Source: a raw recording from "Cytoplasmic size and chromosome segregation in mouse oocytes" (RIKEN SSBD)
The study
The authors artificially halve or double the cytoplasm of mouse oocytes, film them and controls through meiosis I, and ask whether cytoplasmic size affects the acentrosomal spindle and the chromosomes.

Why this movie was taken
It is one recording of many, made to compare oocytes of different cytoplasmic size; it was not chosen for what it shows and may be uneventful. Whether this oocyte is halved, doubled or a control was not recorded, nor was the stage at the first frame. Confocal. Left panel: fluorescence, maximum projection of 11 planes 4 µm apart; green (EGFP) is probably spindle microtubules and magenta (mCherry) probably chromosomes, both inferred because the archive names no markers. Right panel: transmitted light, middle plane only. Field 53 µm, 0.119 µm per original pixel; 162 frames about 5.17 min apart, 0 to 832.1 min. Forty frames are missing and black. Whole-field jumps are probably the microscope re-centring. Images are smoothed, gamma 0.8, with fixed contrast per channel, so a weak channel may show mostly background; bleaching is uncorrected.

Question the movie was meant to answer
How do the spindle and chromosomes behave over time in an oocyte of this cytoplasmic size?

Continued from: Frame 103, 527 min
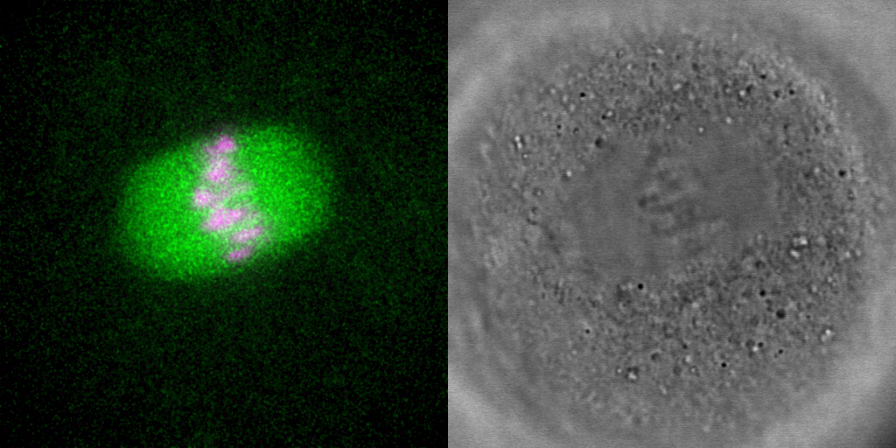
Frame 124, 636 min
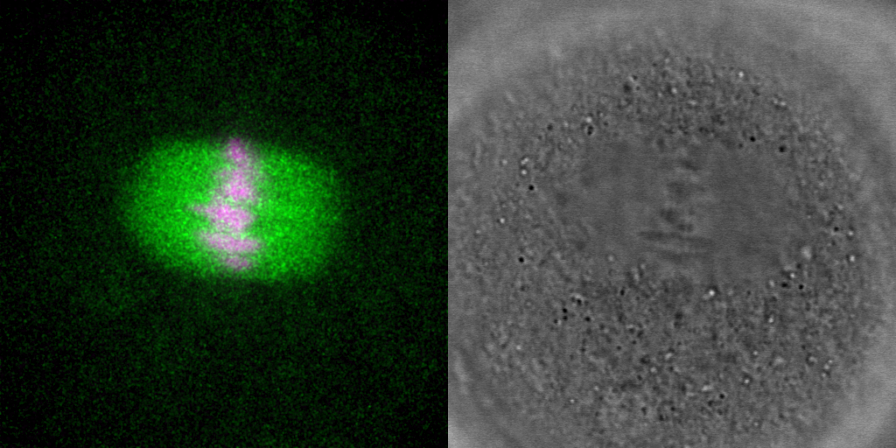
The oocyte holds in metaphase I, and its last displaced bivalent rejoins the plate. A body still lies almost 4 µm toward one pole at 532 min and about 3 µm at 543 min, then merges with the plate by 548 min. After that, no separate chromosome strays poleward through 636 min, and the plate stays about 6–7 µm deep. Its inner bivalents look stretched, with sharp rods 6–8 µm long lying along the spindle axis near one flank, repeatedly from 579 min. One thin chromatin tip also points poleward at 636 min. Sustained bipolar tension resisted by chiasmata and arm cohesin would produce this shape, strengthening the case for biorientation.

The spindle meanwhile swings about 28° by 558 min, wavers, reaches about 33° at 620 min, then turns partly back, with plate and rods turning together, so the attachments survive rotation. It stays near 26 µm long and broad-ended. Neither pole closes on the visible edge, so pole-first migration has not resumed.

Homologues are still joined roughly 10 h after envelope breakdown. Other mouse oocytes often enter anaphase I at around 8–11 h, so this may be ordinary timing; a few unsatisfied kinetochores could also be restraining APC/C through the checkpoint, but these markers cannot show that.

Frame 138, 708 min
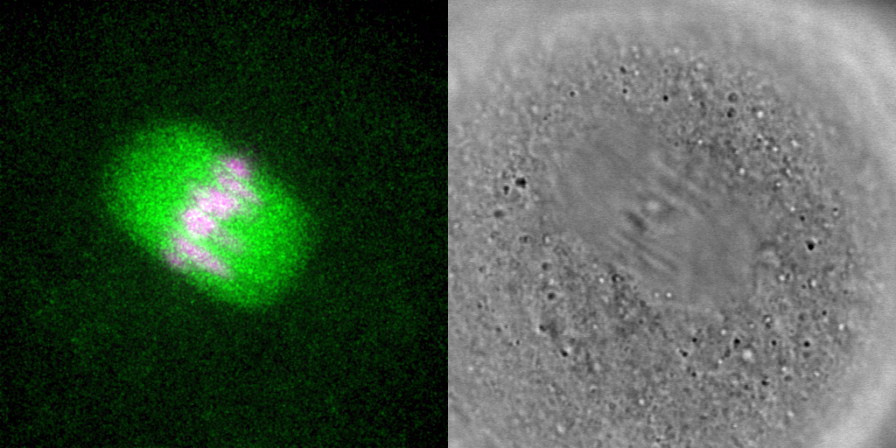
The oocyte is still in metaphase I: its spindle pivots sharply, and the bivalents turn with it without coming apart. The axis changes little through 677 min, swings about 30° by 698 min, then holds. Plate and rods keep their orientation to the spindle throughout, which again indicates attachments robust enough to survive rotation. Actin-driven forces or turning of the whole oocyte could move it; the spindle stays near 26 µm long, with no sustained approach to the visible cell edge.

At 672 min the plate is a neat row about 6–7 µm deep. After the swing it looks slightly stepped, with inner bodies offset 1–2 µm and a flank rod about 8 µm long, but altered tilt could explain this. Parallel rods in transmitted light still fit bipolar tension across intact chiasmata.

Roughly 11 h after envelope breakdown, lack of separation is now on the late side, making checkpoint restraint more plausible. The checkpoint can hold mouse oocytes in metaphase I without visible loss of tension across bivalents, as after DNA damage [PMC5665484], so a good-looking plate does not exclude it. Imaging stress could also delay anaphase.

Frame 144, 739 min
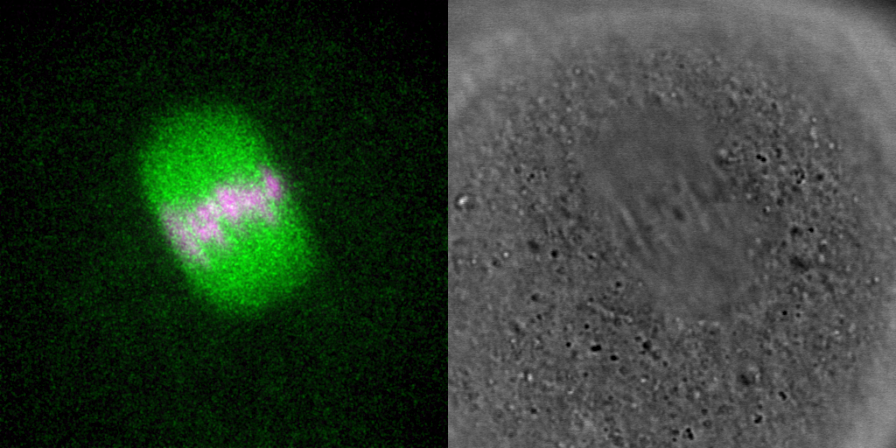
The oocyte remains in metaphase I, and its spindle is pivoting again, with the bivalents turning as a unit and none separating. The axis swings about 20–25°, gradually and mostly after 713 min, and the plate stays roughly perpendicular to it, about 6–7 µm deep. The rods seen in transmitted light also realign with the new axis, so bipolar tension apparently persists through the turn. Rotation of the whole oocyte could still account for the swing.

The long flank rod, sharp at 713 min, becomes a broader, fainter patch by 734 min. A slight roll bringing other bivalents into overlap probably explains this, since chromatin does not split into two poleward sets. The opposite flank keeps a compact body within the plate.

The spindle holds near 26–27 µm with broad ends and shows no clear move to the cortex. At roughly 11.5 h after envelope breakdown the delay has lengthened, which fits checkpoint restraint or imaging stress without distinguishing them.

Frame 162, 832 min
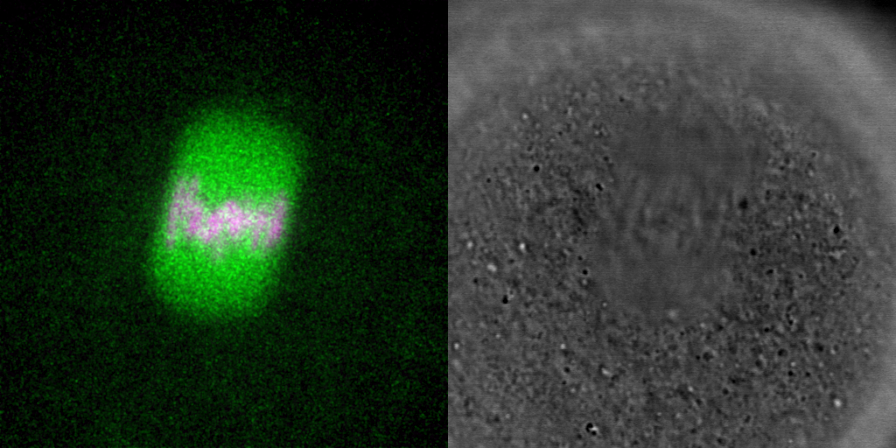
The oocyte reaches the end of the recording still in metaphase I, with its homologues joined about 13 h after envelope breakdown. Separase has therefore probably not yet cut the arm cohesin. The delay is now clearly long, but checkpoint restraint, imaging stress and a failure to activate APC/C remain indistinguishable.

The spindle swings about 43° overall, turning partly back at 765 min before continuing past its earlier axis. The bivalents follow, staying in a band roughly 7–8 µm deep, so the plate withstands yet another rotation. Flank rods about 8–9 µm long lie parallel to the axis at 801 and 832 min, consistent with continued bipolar pulling across intact chiasmata, though overlapping bivalents could lengthen them. At 832 min one flank is offset 1–2 µm toward a pole, probably because of tilt.

The spindle stays near 25–26 µm long and broad-ended, but it is no longer central in view. From about 765 min one pole lies within a few micrometres of the limit of the sharp cytoplasm, while granular cytoplasm extends well over 10 µm beyond the other. This could be late pole-first migration, probably driven by actin, but the blurred edge and possible tilt leave the true distance to the cortex uncertain. No polar body is visible in the field, and segregation accuracy in this oocyte remains untested.

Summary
A mouse oocyte builds its meiotic spindle without centrosomes, then must bi-orient bivalents before cutting the cohesin that joins homologues. This oocyte began in prophase arrest, with chromatin around two nucleoli. Its envelope broke down between 26 and 47 min, and the second chromatin mass moved away and left the field. A microtubule ball surrounded the filmed chromosomes by 78 min and elongated to about 32 µm by 119–150 min, with broad ends.

Bivalents left the spindle ends and gathered into a loose band, mostly between 165 and 186 min. This band persisted, sometimes resembling a belt around the spindle, and one bivalent strayed almost to a pole at 289 min. A recognisable plate formed by 305 min, as the spindle shortened toward 25–26 µm. Individual bivalents still strayed 3–6 µm poleward until 543 min; from 548 min the plate stayed tighter, with rods along the spindle axis that suggest opposing kinetochore pulls across intact chiasmata. The spindle swung repeatedly, carrying its chromosomes with it. Its early approach to the cortex was not sustained, but from about 765 min one pole lay near the blurred cell margin. Homologues were still joined at 832 min.

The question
The movie answers partly. It shows slow, interrupted alignment on a bipolar, broad-ended spindle: an early gathering (165–186 min), a loose band (202–289 min), a first plate (305 min), displaced bivalents (320–326 and 398–543 min), and a steadier plate (548–832 min). It cannot show segregation accuracy, because anaphase was not reached. Nor can it show an effect of size. The cell never lies wholly in the field: cytoplasm runs off one side, so visible outlines of about 50 µm do not indicate reduced cytoplasm. The early spindle, about 32 µm, was longer than the 22–26 µm reached in three other oocytes of the dataset, but spindle length alone cannot assign a size class; mouse–pig nuclear transfers suggest that cytoplasmic composition matters more than volume [PMC4728387]. Rolling and tipping in projection also limit claims about individual bivalents, and marker identities are inferred.

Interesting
1. Metaphase I outlasted about 13 h after envelope breakdown, despite apparent alignment. Two other oocytes of the dataset, also filmed from the germinal-vesicle stage but on another day, entered anaphase about 7.3 and 7.8 h after filming began, so the delay is real and its cause unknown. Checkpoint restraint, failed APC/C activation or imaging stress could explain it. Filming securin or cyclin B1 with Mad2, adding an Mps1 inhibitor, and checking unilluminated siblings would help separate them.

2. The spindle swung repeatedly by tens of degrees while plate and rods turned together. Actin could pivot it, or the whole oocyte could rotate. I am confident of the turning, not its source, nor of how close the spindle finally came to the cortex. Cortical landmarks and full-depth imaging would distinguish these; formin-2 loss would then test actin.

3. Chromatin encircled two nucleoli at the start. The second mass moved from about 18 to 30 µm away by 47 min, the filmed mass gained no signal, and about 18–20 bodies were resolved later, so the two probably did not merge. Two nuclei in one fused cytoplasm, or a second oocyte, both remain possible. Whole-cell imaging, membrane labelling and kinetochore counts in chromosome spreads would decide.

